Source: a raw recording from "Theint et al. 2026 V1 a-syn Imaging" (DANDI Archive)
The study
Lewy body dementias involve alpha-synuclein aggregates in cortical neurons and impaired visual perception. The authors injected primary visual cortex (V1) of Thy1-jRGECO1a mice with alpha-synuclein pre-formed fibrils, which seed aggregates, or a control solution, then imaged the awake mice through a cranial window over the following months, to ask how this pathology affects spontaneous and visually evoked activity.

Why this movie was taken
It is one of many recordings and was not chosen for what it shows. Mouse 285, awake and head-fixed before a black screen, 5 months after injection; no stimulus is stated, and the file does not say whether it got fibrils or control. Two-photon imaging of upper-layer V1. jRGECO1a is a red calcium indicator that brightens in neurons and their processes when they fire; it does not report aggregates. Left: fluorescence. Right: same field, rise above each pixel's 30th percentile in this clip, black 0% to white +88%; faint flickering grain is photon noise. Pixels are 1.1 µm. 150 frames cover 0 to 59.6 s, about 0.4 s apart, each averaging 4 raw frames, so fast events are blurred. The clip is an excerpt (raw frames 2047-2646 of 3000). Frames were rigidly aligned; motion in depth remains and bleaching is uncorrected.

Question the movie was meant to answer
Which neurons or processes, if any, change in brightness without a visual stimulus, and when, where and how strongly?

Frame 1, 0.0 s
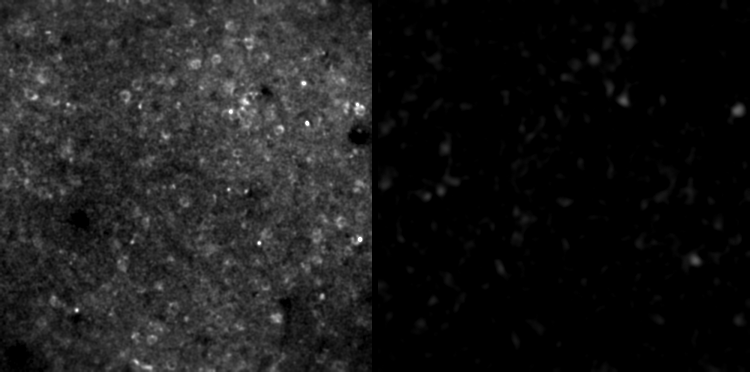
These are mostly excitatory pyramidal neurons in upper-layer V1, since the Thy1 promoter favours projection neurons. Their cell bodies appear as small rings because jRGECO1a fills the cytoplasm and is largely kept out of the nucleus. The haze between them is neuropil, the dendrites and axons too fine to resolve here, and the dark gaps are probably blood vessels, which contain no indicator. When a neuron spikes, voltage-gated channels admit calcium, the indicator binds it and brightens, then dims over hundreds of milliseconds as pumps and buffers clear the calcium. In awake mice, V1 stays active without patterned visual input, driven by recurrent connections, thalamus and arousal or movement. The experiment asks whether synuclein pathology alters that ongoing firing. This animal's treatment is unknown, so its activity cannot be assigned to disease or control.

At this moment the network is sparsely active. A few soma-sized spots, including one near the right edge and one lower on that side, stand moderately above their own low baseline, probably neurons carrying calcium from recent spikes, while most of the population and neuropil sit near baseline. The brightest compact specks in the fluorescence show little matching rise, so they may be indicator deposits or autofluorescent lipofuscin rather than firing cells.

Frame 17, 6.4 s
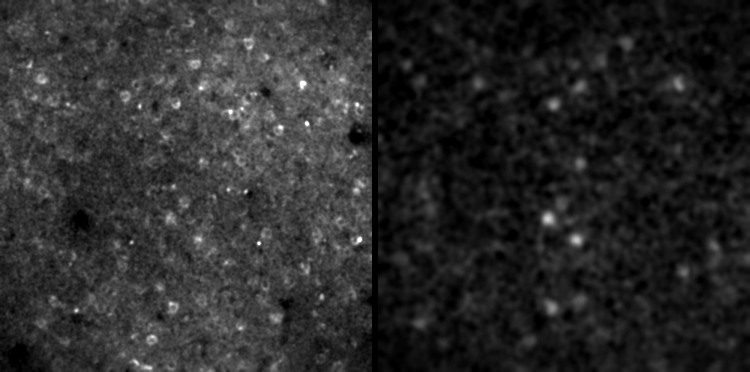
Spontaneous firing here is sparse and keeps changing hands: different neurons become active from one second to the next, with no travelling wave or full-field burst. A lower-left neuron leads, already about 80% above its baseline at 0.8 s together with an upper-right cell, and an upper-left neuron peaks a frame later at 1.2 s. The upper-left cell is back near baseline by 2.0 s, as expected after a brief spike burst. The lower-left one fades more gradually and rises again at 5.2 s, so it probably fired again.

Single neurons keep firing between these moments: an upper-central cell and an upper-right one at 3.6 s, a near-central one at 4.0 s. A left-side neuron and a small upper-right cluster follow at 5.2 s. The network is quietest at 2.8 s and at 5.6–6.0 s, when neuropil is below its resting level. It then recruits two neighbours near the centre plus several weaker somata in one step at 6.4 s. Neuropil rises about 7% with them, perhaps from shared input tied to arousal, though a small depth shift could do the same.

One weak rise at 6.4 s lies against a compact upper-right speck, so an active cell probably sits beside that deposit.

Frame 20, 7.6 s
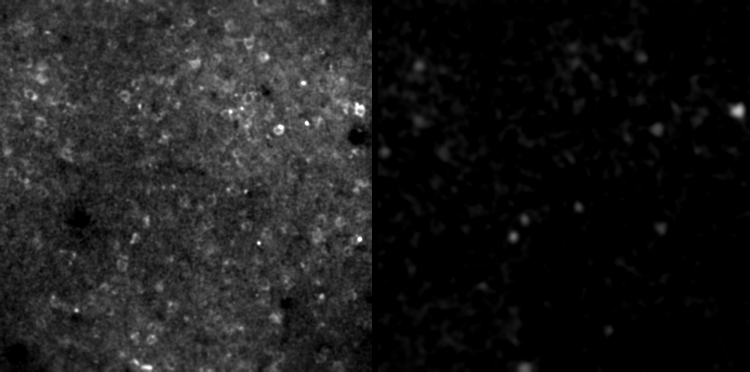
The active set turns over again, and the diffuse signal falls with it. Of the two central neurons, the lower one falls most of the way to baseline by 6.8 s, while the upper one stays bright and another neuron above it brightens further; both fade at 7.2 s. This staggered loss fits separate cells clearing calcium after their own brief bursts.

At 7.2–7.6 s the neuropil sinks across most of the field, from about 7% above its resting level to slightly below it. Resting rings and compact specks keep nearly the same contrast as this happens, so reduced firing and synaptic input in the fine processes is the likelier reading; a small shift in depth cannot be ruled out.

By 7.6 s a neuron beside the right-edge vessel has brightened strongly from near baseline, by about 70%, probably through firing, since it rises while the neuropil falls. Weaker spots, including a pair left of centre, are less certain.

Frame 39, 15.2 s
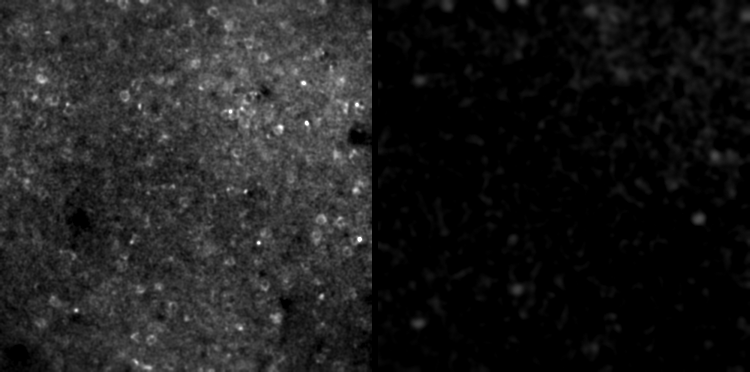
The network stays sparse, but some neurons fire again and again, so activity rotates partly among repeat participants. One upper-right neuron begins to rise at 7.6 s and nears the top of the scale at 8.0 s, is close to baseline by 8.8 s, and fires again more weakly at 11.2, 14.0 and 14.8 s, falling between each. Its return at the same position, while its neighbours follow other time courses, fits separate spike bursts. A right-edge neuron well below the vessel likewise rises weakly at 10.0 and 14.0 s.

Besides the 8.0 s burst, the strongest events are an upper-left neuron that stays near the top of the scale at 10.8 and 11.2 s, with only a weak rise in its neighbour, and a left-of-centre neuron in the upper field at 13.2 s. The right-edge vessel neuron from 7.6 s has faded by 8.8 s, supporting a brief burst.

At 12.8 s the neuropil lifts about 5% across nearly the whole field, then falls by 14.0 s. This may be shared, perhaps arousal-linked, input. A lower-right neuron fires alone at 14.8 s, and by 15.2 s only a few weak somata remain.

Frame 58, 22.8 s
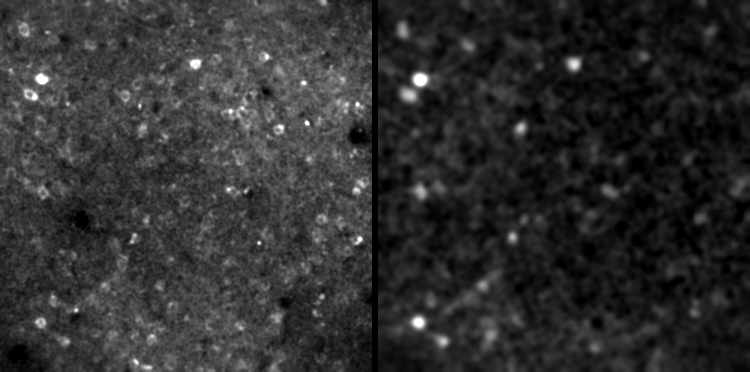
The network moves between near silence and brief co-activation, with single neurons firing strongly in between. At 16.4 s an upper-central neuron, a cell in an upper-right cluster and a lower-left group rise together with the neuropil. Neuropil then drops to about 11% below its resting level at 17.2 s, yet one left-side neuron fires strongly at 16.8 s against that fall. Two lower-right neighbours flare together at 18.0 s, and almost nothing is active at 18.8–19.2 s. A right-side neuron in the upper field follows at 19.6–20.0 s, and two lower neurons at 21.6 s.

A larger episode builds over two frames. An upper-left pair, probably the one seen at 11.2 s, brightens together at 22.4 s. By 22.8 s the upper member is at the top of the scale, and the upper-central and lower-left neurons are bright again. Shared recurrent or arousal-linked input could recruit such groups.

A thin, straight process also lights up in the lower left, probably a dendrite carrying calcium. Resting structure keeps its contrast through these frames, so a change of focus is not needed to explain it, though it cannot be excluded.

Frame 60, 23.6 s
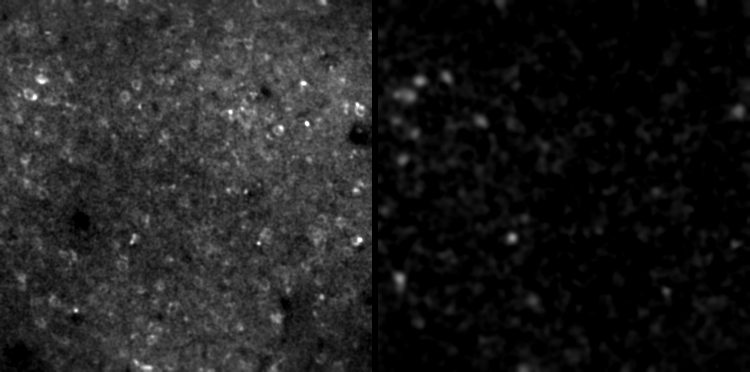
The co-active episode is ending, but its members do not peak together. The upper-left pair began rising together at 22.4 s; the upper neuron has already levelled off near the top of the scale, while its lower neighbour jumps from about 70% to about 110% above baseline at 23.2 s. The upper-central neuron and the bright lower-left neuron are by then already falling. This stagger of about one frame fits separate bursts loosely recruited by shared drive better than one synchronous volley. A left-edge neuron also brightens at 23.2 s.

At 23.6 s both members of the pair drop by half or more and the neuropil sinks from about 6% above its resting level to about 1% below. Calcium clearance can account for this: in Thy1-jRGECO1a mice the signal halves in under 0.2 s in V1 [PMC6181368]. The weak new spots beside the pair and near the right-edge vessel are uncertain.

The process breaks into fragments at 23.2 s and is gone by 23.6 s, which fits calcium clearance. One small left-of-centre cell stays raised throughout, perhaps through continued firing.

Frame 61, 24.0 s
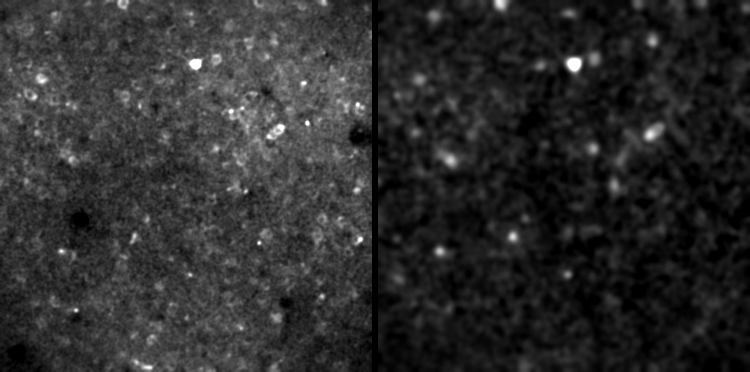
Firing passes to a different set of neurons within one frame. An upper-central neuron jumps from near baseline to the top of the scale, so strongly that its dim resting ring becomes a solid bright soma. Its ring was already in view at 23.6 s, so refocusing alone cannot explain the jump; a burst of several closely spaced spikes probably loaded it with calcium. The weak rise in its right-hand neighbour may be modest firing or scattered light. A cell at the upper edge brightens almost as strongly.

Two touching somata in the upper right also brighten, the lower-left one more. Faint short streaks beside them may be dendrites carrying calcium, though no connection to either soma can be traced. The upper-left pair has faded further or only held, while the small left-of-centre cell climbs.

Two left-side neurons rise by roughly 60–70%, enough to be probable firing. The neuropil rebounds about 8% across the field in the same frame, so diffuse input and scattered somata rise together, as shared drive would predict.

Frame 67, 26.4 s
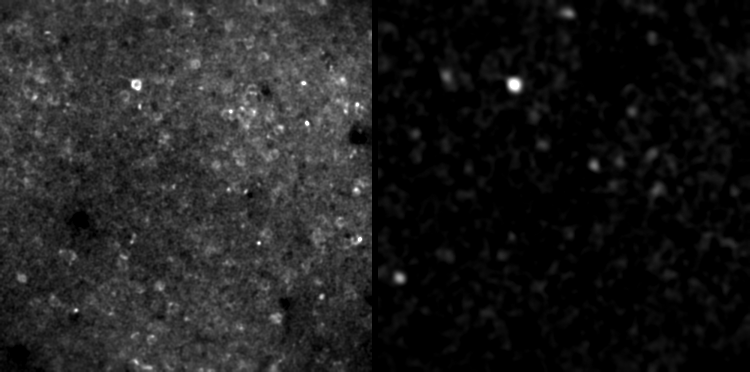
The fullest co-activation so far peaks at 24.4 s, then gives way to near silence. About nine somata stand more than 50% above the neuropil, which itself rises some 12% across the field, consistent with shared drive. The upper-left pair climbs again together, the upper neuron to the top of the scale; its lower neighbour outshines it only at 24.8 s. Recurrence of this later peak hints at similar recruitment each time, but two episodes cannot establish a sequence.

Decay differs among cells. The upper-right touching pair halves within one frame, as calcium clearance allows. The upper-central neuron dims over about a second, slowly enough that a few further spikes are likely. Two lower-left cells fire together: the more central peaks at 24.8 s and fades by 26.0 s, while the left-edge one stays bright from 24.4 to 26.0 s, probably through continued spiking.

A left-of-centre neuron in the upper field brightens at 25.2 s, dips at 25.6 s, then reaches the top of the scale by 26.4 s, probably through renewed spiking. Its nucleus remains dark within the bright cytoplasm. It climbs as the neuropil sinks, so a field-wide brightness change cannot explain it.

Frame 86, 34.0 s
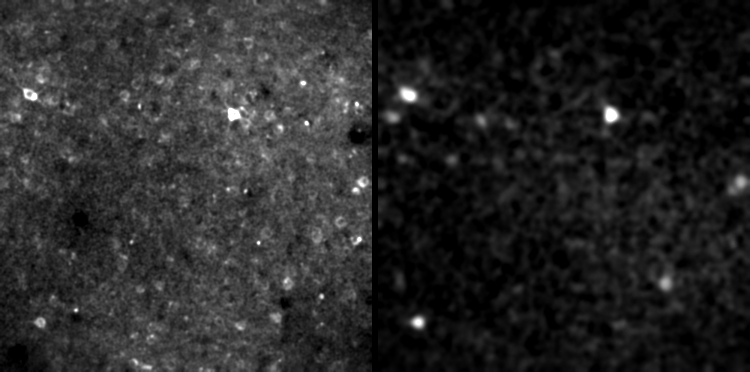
The population passes from its deepest lull so far into two waves of firing. At 27.2 s almost no soma is active and the neuropil is about 12% below its resting level. The left-edge neuron, which had fallen to baseline, restarts first at 27.6 s, and by 28.0–28.4 s its lower-left partner has joined it again. The two therefore fire together in two successive episodes, hinting at shared input.

Other cells follow. A neuron right of centre rises at 28.8 s and nears the top of the scale at 29.2 s with a second central-right cell and a right-edge cell; by 29.6–30.0 s the vessel-side neuron is at the top, joined at 30.0 s by the upper neuron of the upper-left pair, without its neighbour. A lower right-edge cell, closer to the vessel than the one active at 10.0 and 14.0 s, fires repeatedly, peaking at 29.2 and 30.8 s and returning at 33.6 s.

After a calmer stretch, an upper-right neuron last active at 30.4 s reaches the top of the scale at 33.6 s and holds it at 34.0 s, its ring filled. The lower neuron of the upper-left pair and a lower-left neuron also burst at 34.0 s.

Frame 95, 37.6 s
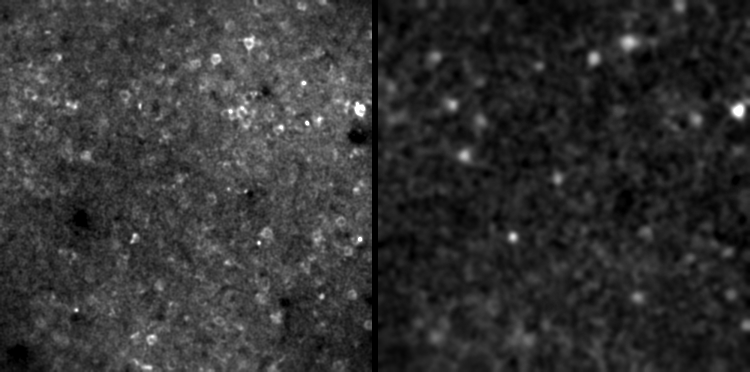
The population runs through another full cycle, from co-activity through near silence to renewed firing. The upper-right neuron drops by about a third at 34.4 s and is near baseline by 35.2 s, a decline that calcium clearance with perhaps a few late spikes can explain. The lower neuron of the upper-left pair stays bright, and the cell just above it joins a frame later than its neighbour did. The order of the earlier episodes is therefore reversed, which weakens the hint of a fixed recruitment sequence. Both are near baseline by 35.2 s, when a separate neighbour of the upper-right neuron flares instead.

Only scattered, brief rises follow, and by 36.8 s somata and neuropil are almost flat. The neuron beside the right-edge vessel, probably the one from 7.6 s, leads the recovery: moderately active at 36.0 s and at baseline by 36.8 s, it rises again at 37.2 s and reaches the top of the scale at 37.6 s. By then neuropil has lifted about 11% across the field and two upper cells and several on the left have brightened. Shared drive could recruit the group, though the weaker rises remain uncertain.

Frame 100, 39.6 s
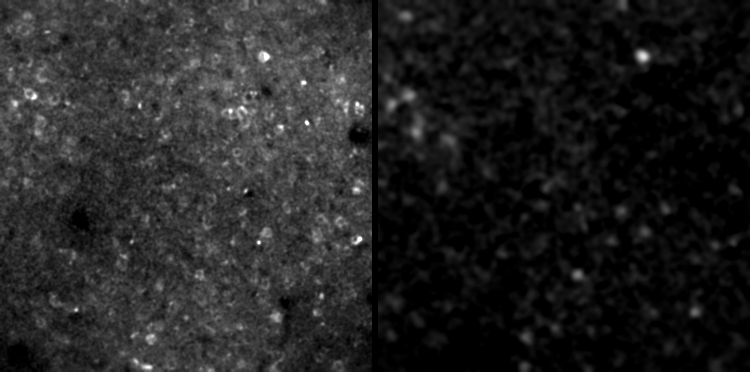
The co-active episode moves to a largely different set of neurons as neuropil climbs to its highest level, about 16% above rest at 38.4 s. The strong right-edge neuron loses more than half its rise at 38.0 s, while five or so somata right of centre and below it brighten together. The lowest has a thin straight process leading up from it, probably a dendrite carrying calcium from the same burst. The process is gone at 38.4 s and its soma is dimming, when an upper-central neuron and another lower-right neuron flare instead.

Two members of the 38.0 s group outlast the others. One dims, then reaches the top of the scale at 38.8 s and stays bright at 39.2 s; the other persists, dips and recovers. The right-edge neuron also fires again at 38.8 s. Renewed spiking is likely in each, because they rise as the neuropil sinks.

By 39.6 s both lower cells are weak and the neuropil is near its resting level, probably as shared input wanes. One upper-right neuron still fires strongly, just above a compact spot seen at 39.2 s that may be a neighbour. Weak rises on the left remain uncertain.

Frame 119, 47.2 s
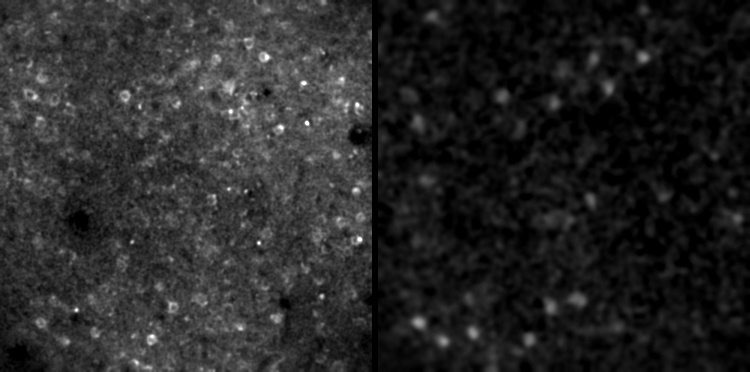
The population passes through two more lulls, with a few neurons recruited again after each. The upper-right neuron falls to baseline by 40.8 s, when nearly all somata are quiet and neuropil is about 9% below rest. Neuropil recovers at 41.6 s together with the upper-right neuron that topped the scale at 34.0 s. A lower-left neuron then reaches the top at 42.0 s, filling its ring; such a local rise is probably a spike burst.

By 43.2 s that cell has faded and an upper-left neuron flares, along with several along the upper edge. The neuropil now rises about 5% in the upper field while the lower left falls about 4% below rest. Regional input could do this, though tissue tilting through the focal plane cannot be excluded. At 44.4 s another co-active group forms, led by a second lower-left neuron, before activity thins at 44.8 s and nearly vanishes at 46.0 s.

The upper-left neuron of 43.2 s restarts first, at 46.8 s. At 47.2 s it has dipped, while the upper-right neuron of 39.6 s, the lower-left one of 42.0 s and a row of lower-left cells are moderately raised. Shared drive may recruit them; resting structure keeps its contrast, so refocusing is not required.

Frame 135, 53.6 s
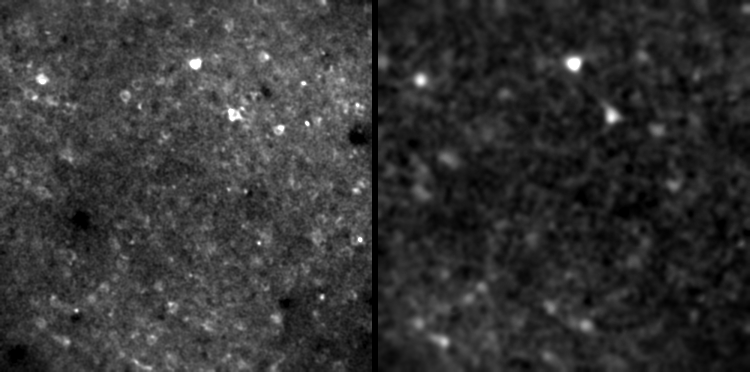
The network runs through several cycles, from silence through a strong co-active episode and a lull to new bursts in a mostly different set of neurons. At 47.6 s a lower-central neuron and the upper-left neuron of 43.2 s fire strongly, and a faint branched process appears in the upper right; streak-like processes light up in the lower right at 48.0 s. Almost nothing is active at 48.4 s.

At 49.2 s widely separated somata at the upper edge, left, lower left and right edge flare together while neuropil lifts about 11%, most in the upper right, where the branched process, probably dendritic, lights up again. Shared drive fits this. Six somata are still strongly raised at 49.6 s, some only then peaking, as the neuropil has already fallen. By 50.4 s the process is gone; one new lower-left neuron bursts, and the upper-right neuron of 39.6 s is moderately raised.

A triangular soma right of centre, where the 34.0 s upper-right neuron lies, is modestly raised at 51.6 s, lost at 52.4 s, then bright at 53.6 s, so it probably fired twice. A thin process extends from it toward an upper-central neuron now filled at the top of the scale. It is probably a dendrite of the triangular cell; their simultaneous brightness does not show a synaptic connection. An upper-left neuron also fires strongly.

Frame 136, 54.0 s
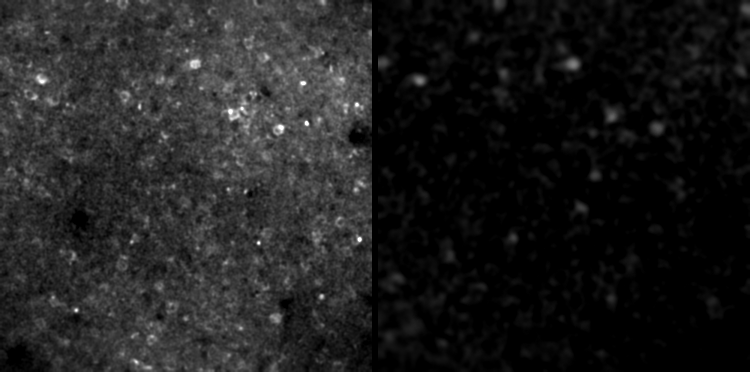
The co-active episode collapses within one frame, at a speed calcium clearance can explain. The upper-central neuron falls from the top of the scale to a moderate level and shows its ring again, and the upper-left neuron and the triangular soma each lose about half their rise. Halving in 0.4 s is expected, since jRGECO1a signals in Thy1 mice halve in under 0.2 s in V1 [PMC6181368]. The process vanishes, and the lower-left and lower-central cells drop to baseline together with the neuropil, which sinks from about 12% above rest to just below it. Shared input has probably ceased; resting structure keeps its contrast, so a shift in depth is not needed, though a small one could add to the fall.

The triangular soma remains a single bright body, with small touching rings at its side that were already visible before the burst. The cell is therefore probably one neuron beside a cluster, and the process most likely belongs to it.

The upper-right neuron that fired repeatedly between 7.6 and 14.8 s holds a modest rise as the field sinks, so it probably still carries calcium from firing. Faint new central spots are too weak to call activity.

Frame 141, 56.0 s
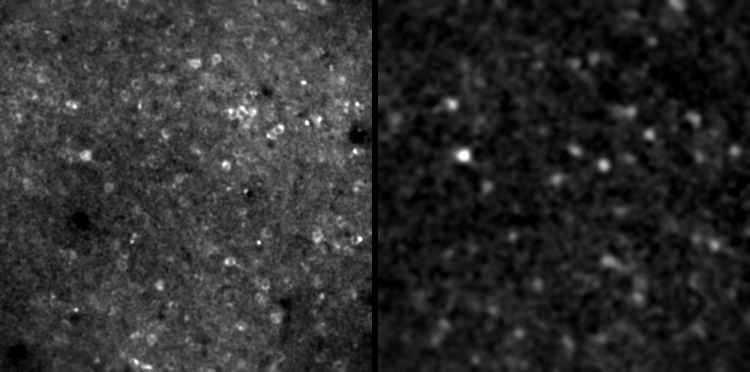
The network passes from a lull into renewed co-activity in about a second. The remaining active somata, including the upper-right repeat participant, are at or near baseline by 54.4 s, and at 54.8 s the neuropil is about 5% below rest, shallower than the troughs at 17.2, 27.2 and 40.8 s. Lost shared input and calcium clearance fit this, though resting structure is also slightly less crisp than usual from 54.4 to 55.2 s, so a small depth shift may contribute.

The neuropil recovers first. At 55.2 s it is back near rest everywhere and slightly above it in the lower half, where it had fallen least; distinct somata brighten only at 55.6 s. This could be dendritic and axonal input building before cells spike, but one small lead is not proof.

Recruitment is staggered: a neuron left of centre peaks at 55.6 s and fades by 56.0 s, even as the neuropil rises, while a left-side neuron jumps from a weak rise to the top of the scale, probably by a spike burst. In the upper-right touching pair, the lower-left partner is now active instead of its neighbour. Around a dozen other somata rise more weakly with the neuropil, as shared drive would predict.

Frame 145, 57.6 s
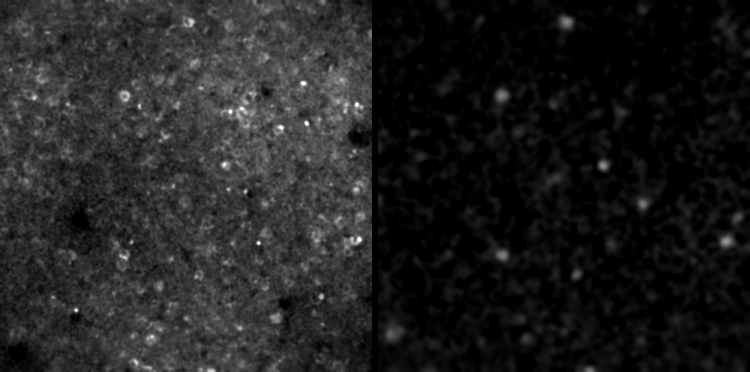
The co-active episode ends within a frame, and a briefer one follows a second later in different neurons. By 56.4 s the brightest left-side neuron has dimmed from about 110% to 40% above baseline and the neuropil has sunk, a fall that fast jRGECO1a clearance can explain [PMC6181368]. A neuron right of centre brightens as the field darkens, then fades stepwise through 57.2 s even though the neuropil recovers, which fits calcium clearing after a spike burst.

At 57.2 s a neuron at the upper edge and another in the upper left jump to near the top of the scale. Both lose about half their rise by 57.6 s but keep visible rings, consistent with brief bursts plus decay. A lower-left neuron, only faint at 57.2 s, and a right-edge cell then brighten moderately as the neuropil sinks, so field-wide brightening cannot explain them.

One neuron near the centre stays raised by about 50% throughout, despite the neuropil swings, probably through repeated spiking.

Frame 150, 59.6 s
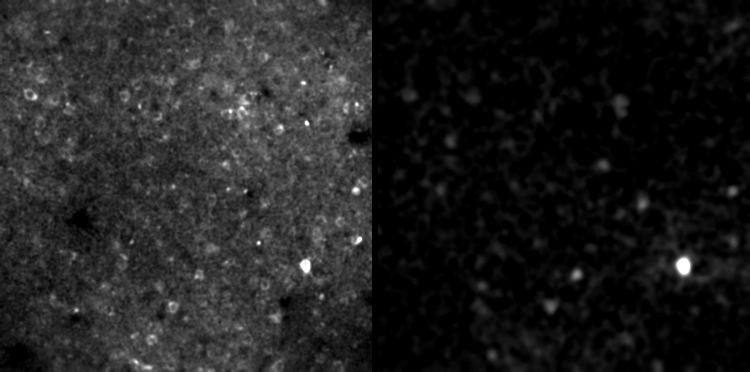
One neuron in the lower right ends the clip with the strongest somatic burst recorded in it, while the network around it quiets. It rises moderately at 59.2 s, then reaches about 150% above its baseline at 59.6 s and becomes a solid soma, probably as closely spaced spikes added calcium. The neuropil is nearly flat elsewhere, so neither field-wide brightening nor refocusing readily explains this. The faint glow around it may be its own dendrites or scattered light. The clip ends before its decay, so how long the burst lasted is unknown.

Before this, activity again changed hands. A lower-left neuron and two upper-central ones peaked at 58.4 s with the neuropil, consistent with shared drive. The neuron right of centre that fired at 56.4 s flared again at 58.8 s and was dimmer by 59.2 s. A lower-central cell, one of those that outlasted the 38.0 s burst, had stayed weakly raised since about 56 s and rose to about 85% at 59.2 s. The near-centre neuron from 57.6 s lapsed, then returned weakly, so its activity is intermittent.

